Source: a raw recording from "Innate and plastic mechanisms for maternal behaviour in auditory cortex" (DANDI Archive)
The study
Isolated mouse pups emit ultrasonic distress calls. Virgin females can come to retrieve pups while co-housed with a mother and litter. The authors image calcium in excitatory or inhibitory neurons of female auditory cortex while playing tones, pup calls and tempo-morphed calls, at several stages around first retrieval.

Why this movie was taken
It samples mouse NV115 (C57BL/6 virgin female, co-housed, tested for retrieval every 12 h) 48 h before she first retrieved. Prototypical calls (most common interval between syllables) and non-prototypical calls were played; the session name lists 71b, j22 and 61f. Sound times are not stored, so brightening cannot be tied to a call. In vivo two-photon imaging, one grey panel: a calcium indicator (type not recorded) in excitatory neurons, brighter as calcium rises with firing. 232 frames at about 3.9 per second, 0 to 59.14 s, cut from raw frames 119-352 of 1220. Running mean of 3 frames (0.8 s), slight smoothing, fixed contrast, gamma 0.7. No motion or bleaching correction; scale not recorded; the view may be rotated or mirrored.

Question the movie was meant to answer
Which excitatory neurons, if any, change brightness while calls are played, when, and how do they differ?

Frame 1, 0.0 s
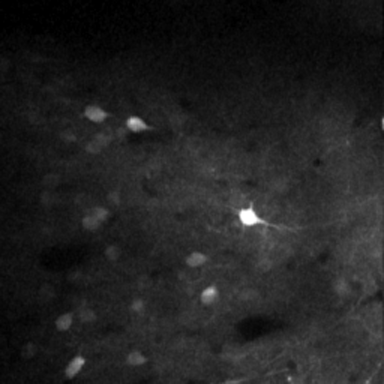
Excitatory neurons of auditory cortex are sitting in their neuropil here, in a virgin female 48 h before she first retrieves a pup. Sound reaches these cells through thalamic and local cortical synapses. In cortex generally, spikes open voltage-gated calcium channels, calcium binds the indicator in the soma, and fluorescence rises quickly, then decays over hundreds of milliseconds or longer as pumps and buffers clear the ion. Local inhibition usually keeps pyramidal firing sparse, so few cells may answer any one call. The experiment asks whether pup calls with typical or altered syllable timing recruit particular neurons before maternal behaviour appears.

At this moment about ten somata stand clearly above the neuropil, and several fainter ones probably lie partly out of focus. One neuron saturates the display and shows its dendrites; it could be firing strongly, but it could equally hold more indicator or have chronically high calcium, and further rises in its soma would be hidden. A cell below it is brighter on one side, perhaps where cytoplasm surrounds a dimmer nucleus. Dark oval gaps are probably blood vessels, and the diffuse haze comes from unresolved dendrites and axons. A single frame gives only baseline brightness, so no cell can yet be called responsive.

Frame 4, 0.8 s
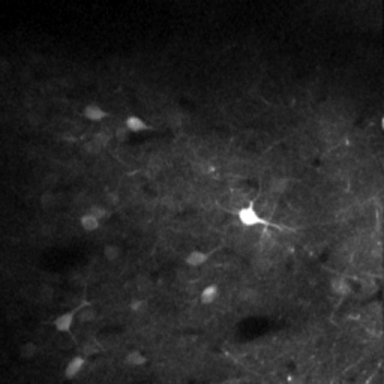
Several excitatory neurons are firing nearly together, in a brief wave that also lights much of the neuropil. Within 0.8 s the lower-left neuron brightens by about 60% as its dendrites appear, a soma near the right edge gains about 40%, and one of the blurred pair above the large vessel gap begins to rise. Thin dendrites and axons emerge across the field, including the finer dendrites of the saturated neuron and a process of the oval cell beside it. Spikes that invade dendrites would raise calcium in soma and arbor together, and shared synaptic drive could recruit several cells at once.

A change of focal plane could also reveal fine processes, but the tissue hardly shifts, vessel gaps and resting somata keep their outlines, and two upper-left somata dim as others rise, so activity is the better reading. The oval soma gains only about 10%, and the saturated soma is uninformative. The wave could follow a sound or be spontaneous; without sound times neither can be chosen.

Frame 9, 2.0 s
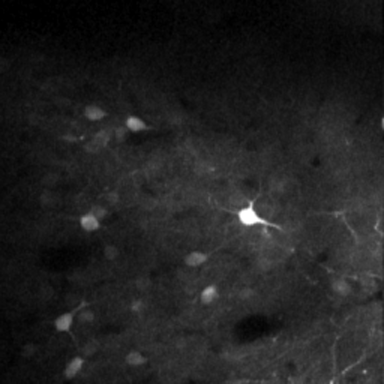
The wave of firing is passing, and its neurons now separate by timing. The soma above the large vessel gap keeps climbing, to about 2.4 times its starting brightness, and short processes show beside it; its centre brightens along with its rim, as a strong calcium rise above and below the nucleus would produce. Its faint neighbour hardly changes. The lower-left neuron peaks near 1.5 s, and its soma and main dendrite then dim together, while the right-hand soma is already fading. Clearance by pumps and buffers would lower calcium in each cell along its own course in this way.

Fine processes also come and go one by one. A branched process near the right edge appears from about 1.3 s as much of the earlier neuropil signal fades, so it probably belongs to a neuron that fired slightly later. Two upper-left somata continue to dim from brighter states, as after firing before the clip began. With landmarks fixed, a shift in depth is not needed to explain this exchange.

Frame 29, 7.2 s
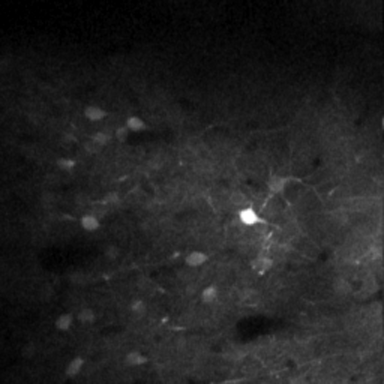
Calcium is clearing from the neurons that were active at the start, and then a second group fires. From 2 to 5 s the lower-left neuron loses its dendrites and about half its brightness, and the lopsided cell and an upper-left soma dim smoothly. The upper-left soma follows a single exponential decay of about 6 s, as calcium clearance would give. The soma above the vessel gap falls by about a third, so it too behaves like a cell recovering from firing.

Between 5.4 and 6.4 s the irregular cell below the saturated neuron nearly doubles in brightness together with its beaded processes, then fades. A small soma at the left rises from about 5.9 s. The hazy cell beside the saturated neuron almost doubles from about 6.1 to 7.2 s, as dendrites radiate from it. Each soma rises with its own processes and at its own time, while the vessel gaps and the oval cell stay unchanged, which a shared change of depth would not produce. No sound can be linked to either group.

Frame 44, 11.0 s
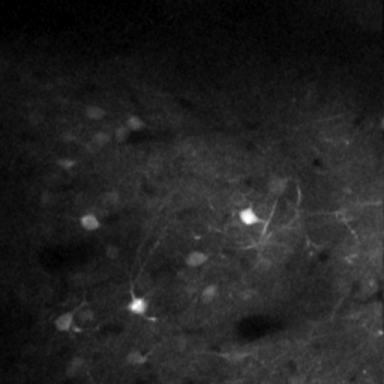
A compact neuron to the left of the lopsided cell is firing, probably in repeated bouts. Its soma rises from about 7.7 s, pauses at a middle level near 9 to 9.5 s, and climbs again to about five times its earlier brightness by 11.0 s. The stump of its upward dendrites and a swelling on a lower dendrite brighten in step with the soma, as expected when successive spikes load soma and dendrites before calcium can clear. The pair of long thin dendrites becomes visible only once the signal is strong.

Two bright process fragments beyond the swelling were lit before this cell fired, and they fade where they are. They do not move toward the soma, so they are probably other cells' processes rather than an oblique dendrite passing through the plane.

The small left soma peaks near 9 s and decays, the beaded cell and the hazy cell fade, and the lower-left neuron starts a new rise near 9.7 s. A curved process near the saturated neuron lights from about 8.4 s while that soma dims, so it probably belongs to another cell.

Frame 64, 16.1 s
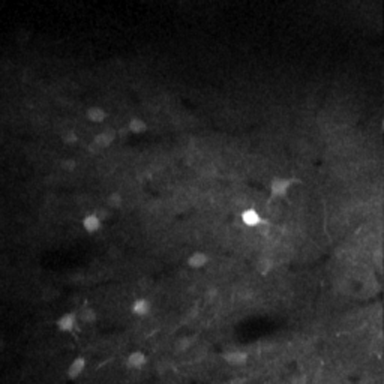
The compact neuron's calcium peaks and begins to clear. Its soma is brightest near 11.8 s, falls to about 70% by 13.1 s and holds there until 15 s. Its dendrites dim in parallel, as after a strong bout followed by weaker firing. Other neurons take over in turn: a spindle-shaped soma at the bottom flickers up at about 11.5 s, the soma above the vessel gap peaks near 11.8 s, the lower-left neuron climbs to a plateau, and a bottom-left soma more than doubles between 13.3 and 14.3 s. The saturated neuron recovers brightness and its dendrites reappear from about 12 s, while the hazy cell above it rises at 12.0 to 13.1 s and again near 15.5 s with its short dendrites.

From about 15.4 s the tissue truly moves. Somata and vessel gaps shift sideways together by about an eighth of a soma's width, and many quiet cells brighten at once. The compact neuron's sharp drop at 16.1 s coincides with this, so that last step is not clean calcium clearance.

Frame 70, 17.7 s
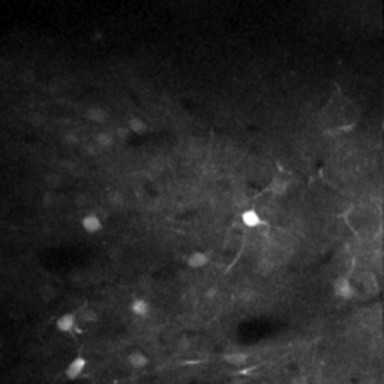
The cortex is still displaced, and several neurons fire during or just after the movement. The whole tissue stays shifted by about an eighth of a soma's width, and the background has brightened by about a quarter, so small uniform rises here mean little. The larger changes are specific to cells. The bottom-left soma doubles and gains a process, and a soma near the right edge brightens about 2.5-fold, almost all of it after 17 s. The branch above that soma appears within about half a second of it, which the 0.8 s averaging cannot order, so soma and branch could well share one bout of spikes.

Fine processes light across the field near 17.5 s. Movement could coincide with a change in arousal that excites many cortical cells, but no behaviour is recorded here. The hazy cell fades as separate processes appear around it, and a long curved process lights below the saturated neuron although that soma does not rise. Firing probably dominates the large changes, with a small depth change contributing.

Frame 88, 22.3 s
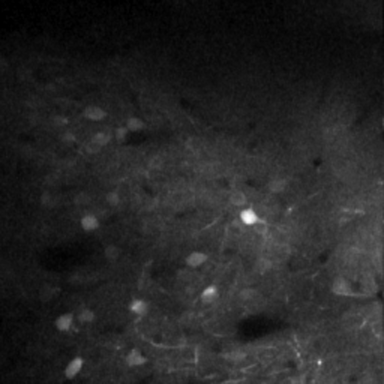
The tissue settles back by about 19.2 s, and excitatory neurons go on firing one after another. The bottom-left soma and the right-hand soma both peak at 18.2 s and then decay smoothly over several seconds. Their decays fit single exponentials of about 6 and 4 s, as calcium clearance would. A small upper-left soma with a bright edge peaks at 19.7 s, and a brighter neighbour blips near 21.5 s.

The neuron below the saturated one fires next. It creeps up from 17.7 s, about doubles between 20.0 and 20.7 s, strongest along one edge, partly decays, and rises again near 22.8 s. A process leading toward it shows at 20.2 to 20.7 s. The curved process beside the saturated neuron was brightest near 18 to 19 s, before most of this rise, so its owner is uncertain.

As the right-hand branch fades, a flat-based profile with its own process appears beside it, probably another cell or dendrite becoming active, since vessel gaps stay put. Its appearance does not conflict with clearance in the first cell. No call response can be assigned.

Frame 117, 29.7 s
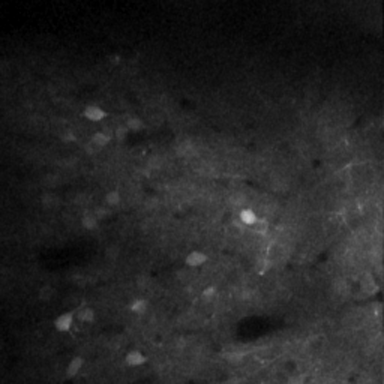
An upper-left excitatory neuron fires on its own. Its soma about doubles from 27.6 to 28.7 s, gains short processes at both ends, and peaks near 29.2 s while its neighbours stay dim. Firing would raise calcium in soma and dendrites together like this. Near the vessel to its right, a hazy cell gains a bright edge as nearby branches light at about 24.8 s, then fades, probably as a smaller event of the same kind.

The same processes return along the same paths. The one below the saturated neuron, with its bright tip, is visible at 23.6 s, fades and comes back at 29.7 s, and a long curved process near the bottom lights twice between 22.5 and 26.5 s. Somata and vessel gaps stay in place, so repeated activity in fixed processes explains this better than a moving focal plane.

Meanwhile the saturated neuron loses about a third of its brightness, and the cell above the large vessel gap and the bottom-left cell fall by about half, as calcium clears after their earlier firing. Without sound times, none can be called call-responsive.

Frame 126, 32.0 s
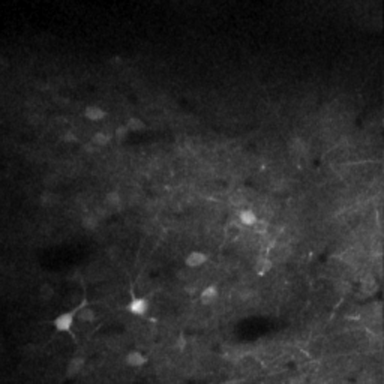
Two excitatory neurons near the lower left fire almost together. The compact neuron, which also rose at 7.7 to 11.8 s, triples in brightness between about 30.0 and 32.0 s. The stump of its dendrites and the swelling on its lower dendrite climb with it, and the pair of long thin dendrites shows from 31.2 s. Its neighbour farther left, with one thick dendrite, nearly doubles from 29.7 to 31.2 s, soma and dendrite in step. Repeated spikes could load both compartments this way, while the oval soma and the quiet cell beside the thick-dendrite neuron barely change.

The same dendritic paths lit during the compact neuron's earlier event, and the tissue does not shift measurably, so this looks like a second calcium event in a fixed arbor. A small forked fragment appears at 30.2 s, before the long dendrites; it may belong to another cell.

The upper-left soma decays with a time constant near 3 s and loses its end processes, as calcium clearance after its own firing would produce. The common timing of the two rising cells could reflect shared input.

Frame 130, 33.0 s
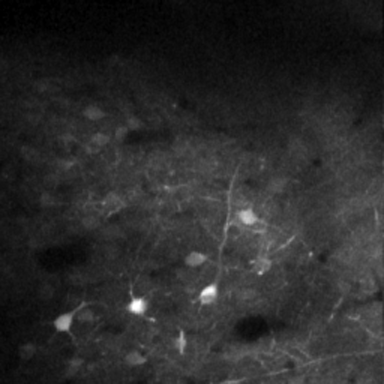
A pyramidal neuron right of centre fires strongly, as part of a wider burst. Its soma doubles between 32.0 and 33.0 s, most at the pole facing a long, probably apical, dendrite, and short basal processes appear. The middle of the dendrite brightens over the same second and is clear by 32.5 s; the stretch nearest the soma rises too but stays fainter. In layer 5 pyramidal cells of visual cortex, trunk and somatic calcium signals are tightly coupled (PMC6974354), and the 0.8 s averaging here would hide any real delay between them. This is the cell that brightened at 20 to 23 s.

At the same moment a small vertical spindle-shaped profile below also doubles, the compact neuron reaches its peak, the saturated neuron begins a new rise, and more fine processes light across the field than at any earlier time in the clip. The upper-left and bottom-left somata keep decaying, so the burst is shared but selective. Vessel gaps and outlines hold, and a depth shift is not required. A sound could have triggered the burst, but no sound time is available to test it.

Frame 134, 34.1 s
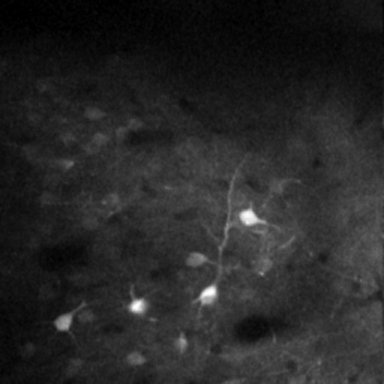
The early saturated neuron fires again. Its soma rises by almost half between 33.0 and 34.1 s, as a short upper process and the dendrite at its lower pole emerge together from about 33.5 s. Spikes invading the dendrites would light soma and processes this way. The hazy cell above it begins to regain its processes, and the oval soma on the other side of the apical dendrite hardly changes.

The pyramidal neuron below continues upward more slowly and fills toward its base as its basal dendrites, an oblique branch and the proximal apical dendrite strengthen. That continuity, and the shared rise, support assigning the apical dendrite to this cell.

The burst is meanwhile decaying elsewhere: the small spindle-shaped profile, the compact neuron and the neuropil fade, and a long fibre at the lower right dims. Their peaks and declines follow separate courses while landmarks stay fixed, as calcium clearance from individual cells would give. No call response can be assigned.

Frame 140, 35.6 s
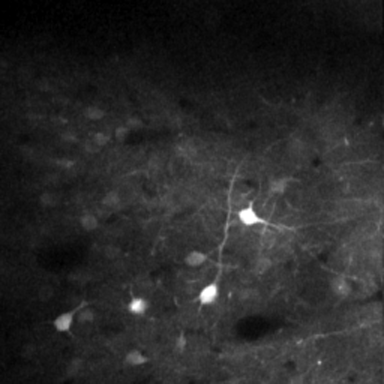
The saturated neuron fires a second bout, and activity spreads to other cells. Its soma dips near 34.6 s, then climbs back to saturation by 35.6 s. Its lower dendrite nearly doubles over the same second and becomes visible farther out, until it forks and lines up with a faint fibre running toward the right edge. Back-propagating spikes reach such distances within milliseconds, but thin distal branches hold little indicator, so calcium that builds over several spikes would make them visible last. The faint outer fibre may be a crossing process.

The pyramidal neuron also gains about a fifth, while its apical dendrite peaks near 34.6 to 35.1 s and starts to fade, perhaps because thin processes clear calcium faster than a soma. From about 34.8 s a hazy right-hand soma with a bright spot nearly doubles, the hazy cell above the saturated neuron brightens, and many fine processes and a long lower-right fibre light. The lower-left somata hardly change. No call response can be assigned.

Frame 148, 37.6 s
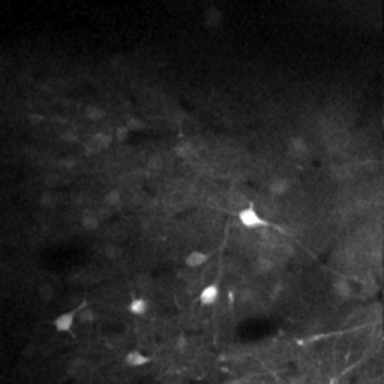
A soma near the bottom, steady for the previous 15 s, fires clearly: it rises by half between 35.6 and 37.6 s, most of it by 36.4 s. A bright upright process beside the pyramidal cell and a faint soma high in the dim upper tissue rise over the same second, so several separate cells join in.

The cells active before are clearing. The hazy cell above the saturated neuron and the right-hand soma lose about a quarter. The apical dendrite fades to less than half while the pyramidal soma loses only a tenth, as expected if thin processes shed calcium faster. As it fades, a process from the oval soma is seen joining its path, so two processes may overlap there. The saturated neuron's soma stays at the display limit; one outer fibre fades and another, running past a small dark gap toward the right-hand soma, remains visible, probably through different cells' axons or dendrites.

The long lower-right fibre brightens and gains a bright end from about 36.4 s, perhaps calcium at a swelling or bend. No call response can be assigned.

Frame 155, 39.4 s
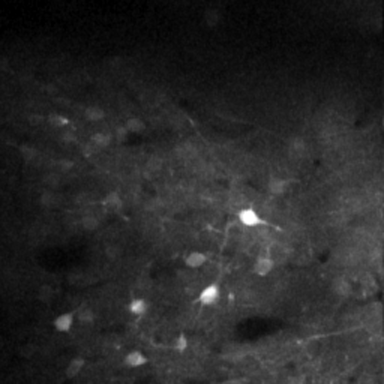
Another set of excitatory neurons fires while the bright ones stay bright. The irregular soma below the saturated neuron rises by about 60% between 38.7 and 39.4 s, with a bright rim and an upward process; the same cell and processes were active near 6 s and 33 s. At the bottom, the small spindle-shaped profile regains most of its 33 s brightness by 39.4 s, and a thin process beside it lights. A small upper-left soma with a bright edge, the cell that fired near 19.7 s, triples from about 38.9 s. Each returns in the same place with the same shape, as repeated events in fixed cells would.

Other signals clear meanwhile. The lower-left neuron loses a fifth, the oval cell's process disappears, and the lower-right fibres fade. A long oblique fibre lights by 38.4 to 38.9 s pointing toward the top of the apical dendrite, perhaps as its continuation, then weakens. The tissue does not shift measurably, so different activity patterns, rather than a new depth, probably explain the exchange. No call response can be assigned.

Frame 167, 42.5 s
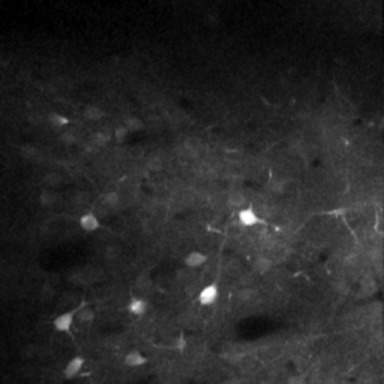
Excitatory neurons fire in a quick succession that no single movement could order. The small spindle-shaped profile peaks at 39.9 s and loses half its brightness by 42.5 s. The bottom-left soma rises more than threefold by 41.0 s and starts to decay. The left-hand neuron above the large vessel gap then triples from 41.5 to 42.5 s and shows several thin dendrites, and the lower-left neuron rises by about half with its thick dendrite over the same second. Some cells are already clearing while others rise, and the oval soma stays steady.

The pyramidal neuron regains some brightness, and its apical dendrite lights again from 39.4 to about 41 s. It runs past the saturated neuron and meets the oblique fibre, which supports the continuation I suggested; dendrite and soma rising together again fits renewed firing. A branched arbor near the right edge lights by 42.5 s.

The upper-left bright-edge soma stays high for over 2 s, as repeated firing or slow clearance could maintain it. Shared input could pair the 42 s rises, but no call can be assigned.

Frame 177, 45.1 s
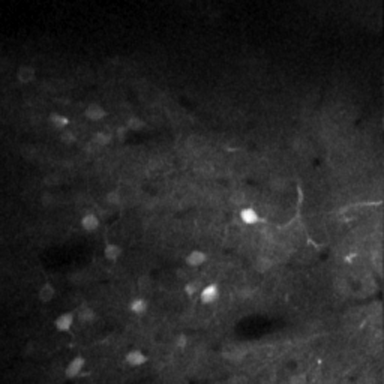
Two previously quiet neurons fire as the last group clears. A soma beside the pyramidal cell doubles between 44.3 and 45.1 s, and one next to the large vessel gap also doubles by 45.1 s, with thin processes showing around it. A faint ring at the far upper left begins to rise from about 44.8 s; its dim centre is probably a nucleus that excludes the indicator, so even an active cell can appear as a ring.

The neuron above the vessel gap, the bottom-left soma and the lower-left neuron decay along their own courses with their dendrites fading, as expected of calcium clearance, and the pyramidal soma falls by about 30% as its apical dendrite disappears.

Beyond the saturated neuron's dendrite, which ends in a bright spot at 42.5 s, a curved arm lights from 43.0 s and strengthens until 45.1 s. The saturated soma and the dendrite nearest it dim throughout, and the same arm lit at 8.4 to 11 s while that soma was dimming, so it probably belongs to another cell and only crosses here. No call response can be assigned.

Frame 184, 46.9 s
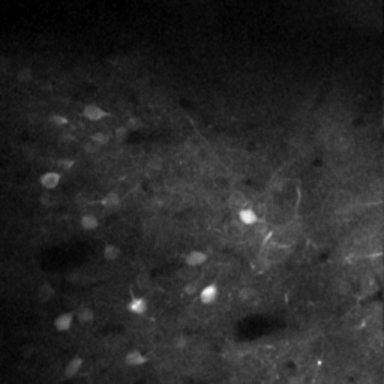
A left-hand excitatory neuron fires abruptly from silence. It is barely visible until 45.6 s and four times brighter by 46.9 s, and it brightens as a ring because its nucleus probably holds little indicator. A second soma above it doubles over the same half second and an upper-left soma also rises, so a small local group is active together. The cell by the large vessel gap and the one beside the pyramidal cell are already decaying from the bout at 45 s, and the far upper-left ring peaks near 45.6 s and fades.

The compact neuron left of the pyramidal cell fires for at least the third time: it rises by about 70% from 46.1 s, with its upward dendrite and the swelling on its lower dendrite brightening as in its earlier events. The pyramidal soma partly recovers, and the oval soma stays steady.

The curved process by the saturated neuron begins to fade as a rod-like segment lights below it. These are probably different cells' processes, since somata and vessel gaps keep their positions. No call response can be assigned.

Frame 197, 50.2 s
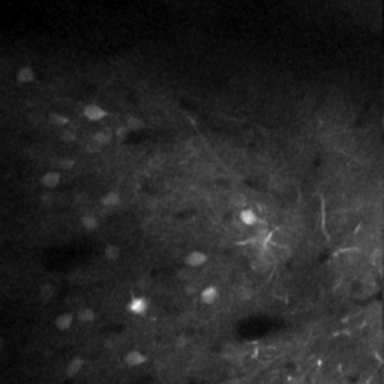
Calcium clears from the left-hand ring neuron along a smooth course. Having peaked at 46.9 s, it loses half its brightness in about 2.3 s, with a time constant near 3 s, in the same place. A fast rise followed by an exponential decay without tissue movement is the expected signature of a brief bout of firing. The pyramidal neuron also falls, by about 40%, evenly and without changing outline, and the saturated neuron loses a quarter; the oval soma holds steady.

The far upper-left neuron fires a second time, almost tripling from 48.4 to 49.4 s before it decays. The compact neuron left of the pyramidal cell climbs to a peak near 47.9 s and stays high while the upward dendrite fades, as repeated firing with faster clearance in thin processes could produce.

The rod-like segment brightens to a maximum near 49.2 s and side arms converge on it, probably dendrites near a soma just outside the plane. A fibre below them returns along its earlier path, and new processes light near the right edge from 49.2 s. No call response can be assigned.

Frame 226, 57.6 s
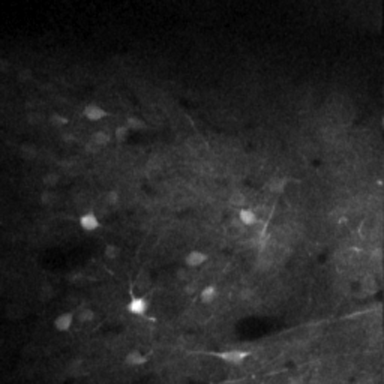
The left-hand neuron above the large vessel gap fires in two bouts. Its soma doubles from 53.5 to 54.3 s, starts to decay, then climbs to four times its resting level by 57.3 s with short processes. It rose the same way, with the same outline, at 41.5 to 42.5 s, so repeated spiking explains it better than a plane leaving its nucleus.

Other cells follow their own rhythms. An upper-left soma shows small rises near 51.5 and 55 s, the hazy cell above the saturated neuron brightens with its dendrites at 52.2 to 53.0 s, and the lower-left neuron rises by about 80% with its dendrite from 53 to 54.3 s. The compact neuron left of the pyramidal cell regains its peak from 55.8 s as the same dendrite stump and swelling light again. Toward 57.6 s a spindle-shaped neuron and long fibres begin to brighten near the bottom.

Arms converge around the rod-like segment, strongest near 52.7 s, then fade to one oblique process; dendrites of an out-of-plane cell are probably being seen. The pyramidal and saturated neurons keep dimming. No call response can be assigned.

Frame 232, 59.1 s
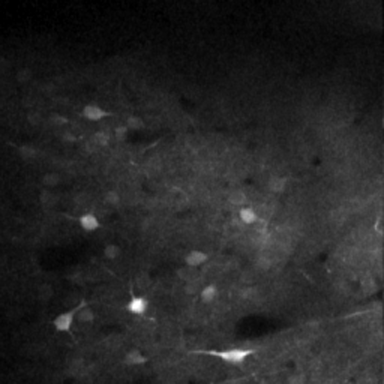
A spindle-shaped neuron near the bottom fires strongly as the clip ends. Having begun near 57.3 s, its soma doubles again from 57.6 to 58.9 s, to about four times its resting level, together with its tapering process and with nearly the same outline, as repeated spikes could produce. It gave a smaller rise in the same place at 11.5 s. The lower-left neuron joins from about 58.4 s: its soma brightens by half as a thick dendrite and finer processes light, so soma and arbor rise together.

The left-hand neuron above the vessel gap has begun to decay, losing about a fifth, while the compact neuron stays near its maximum as its lower dendrite fades. The oval soma stays nearly steady.

Over this minute about twenty neurons brighten, at different times. Several, including the ring neuron at 46.9 s and the bottom-left neuron at 18.2 and 41.0 s, rise within about 1 to 2 s and decay smoothly over several seconds, as calcium transients do. These are good evidence of firing, but without sound times none can be called call-responsive.

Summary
Excitatory cortical neurons gain calcium as they fire, and their indicator reports it in soma and dendrites. Over this minute about twenty neurons brightened in changing combinations. Many gave classic calcium transients: a rise over roughly 1 to 2 s, then a smooth decay with time constants of about 3 to 6 s. The ring-shaped left-hand neuron did so at 46.9 s and the bottom-left neuron at 18.2 and 41.0 s. Dendrites lit with their own soma and returned along the same paths, as in the compact neuron left of the pyramidal cell at 11.8, 33.0, 47.9 and 57–59 s.

Movement does not explain this. Apart from 15.4–19 s, when the tissue slid by about an eighth of a soma's width and the background brightened by about a quarter and stayed brighter, somata and vessel gaps stayed in place. Depth was not measured directly, but the same cells reappear unchanged, and quiet ones such as the oval soma vary little.

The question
Partly answered. Many excitatory neurons change brightness, at different times and with different shapes. Some fire briefly and once or twice: the ring neuron (46.9 s), the bottom-left neuron (18.2, 41.0 s), the right-hand soma (mainly 18.2 s) and the small vertical spindle-shaped profile (33.0, 39.9 s). Some fire repeatedly: the neuron above the vessel gap (1.8, 11.8, 42.8, 54.3, 57.3 s), the lower-left neuron (1.5, 12–15, 32, 42, 59 s) and the compact neuron. Some stay high: the saturated neuron (bright at the start and again 35–41 s) and the pyramidal neuron (up at 32–35.6 s, falling from about 43 s). The larger spindle-shaped neuron flickers at 11.5 s and fires strongly from 57.3 s. Whether any change follows a call, or differs between prototypical and altered calls, is not answered: sound times are missing.

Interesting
1. Firing is distributed across cells rather than shared. After 19 s, brightness changes in different somata are almost uncorrelated on average, though many fine processes light together near 17.9 and 32.8 s. In awake rat auditory cortex, sounds drive strong firing in fewer than 5% of neurons at any instant (PMC2214813). I am confident of the variety, but cannot say which events are sound-driven. Aligning traces to stored sound times would tell.

2. Calcium clears slowly. Brightness halves in about 1.3 to 6 s in different cells, against about 1.8 s for virally expressed GCaMP6s in mouse motor cortex (PMC4177405). Continued firing probably lengthens the slow cases, with indicator level contributing. The indicator is not recorded, so my confidence is moderate. Recording spikes in the same cells would separate these.

3. A curved process that seems to leave the saturated neuron lights at 8.4–11 s and 43–46 s while that soma dims, so it probably belongs to another cell. In layer 5 neurons of visual cortex, dendritic and somatic calcium are tightly coupled (PMC6974354), and the pyramidal, compact and lower-left neurons fit that here. A depth stack tracing the process would test it.

4. The larger spindle-shaped neuron has a long process along its axis, unlike the pyramidal cell, and is active at the same place in a later recording of this field. It could be an unusually oriented excitatory neuron, an obliquely cut pyramidal cell or an off-target interneuron. My confidence is low; staining for excitatory and inhibitory markers would identify it.

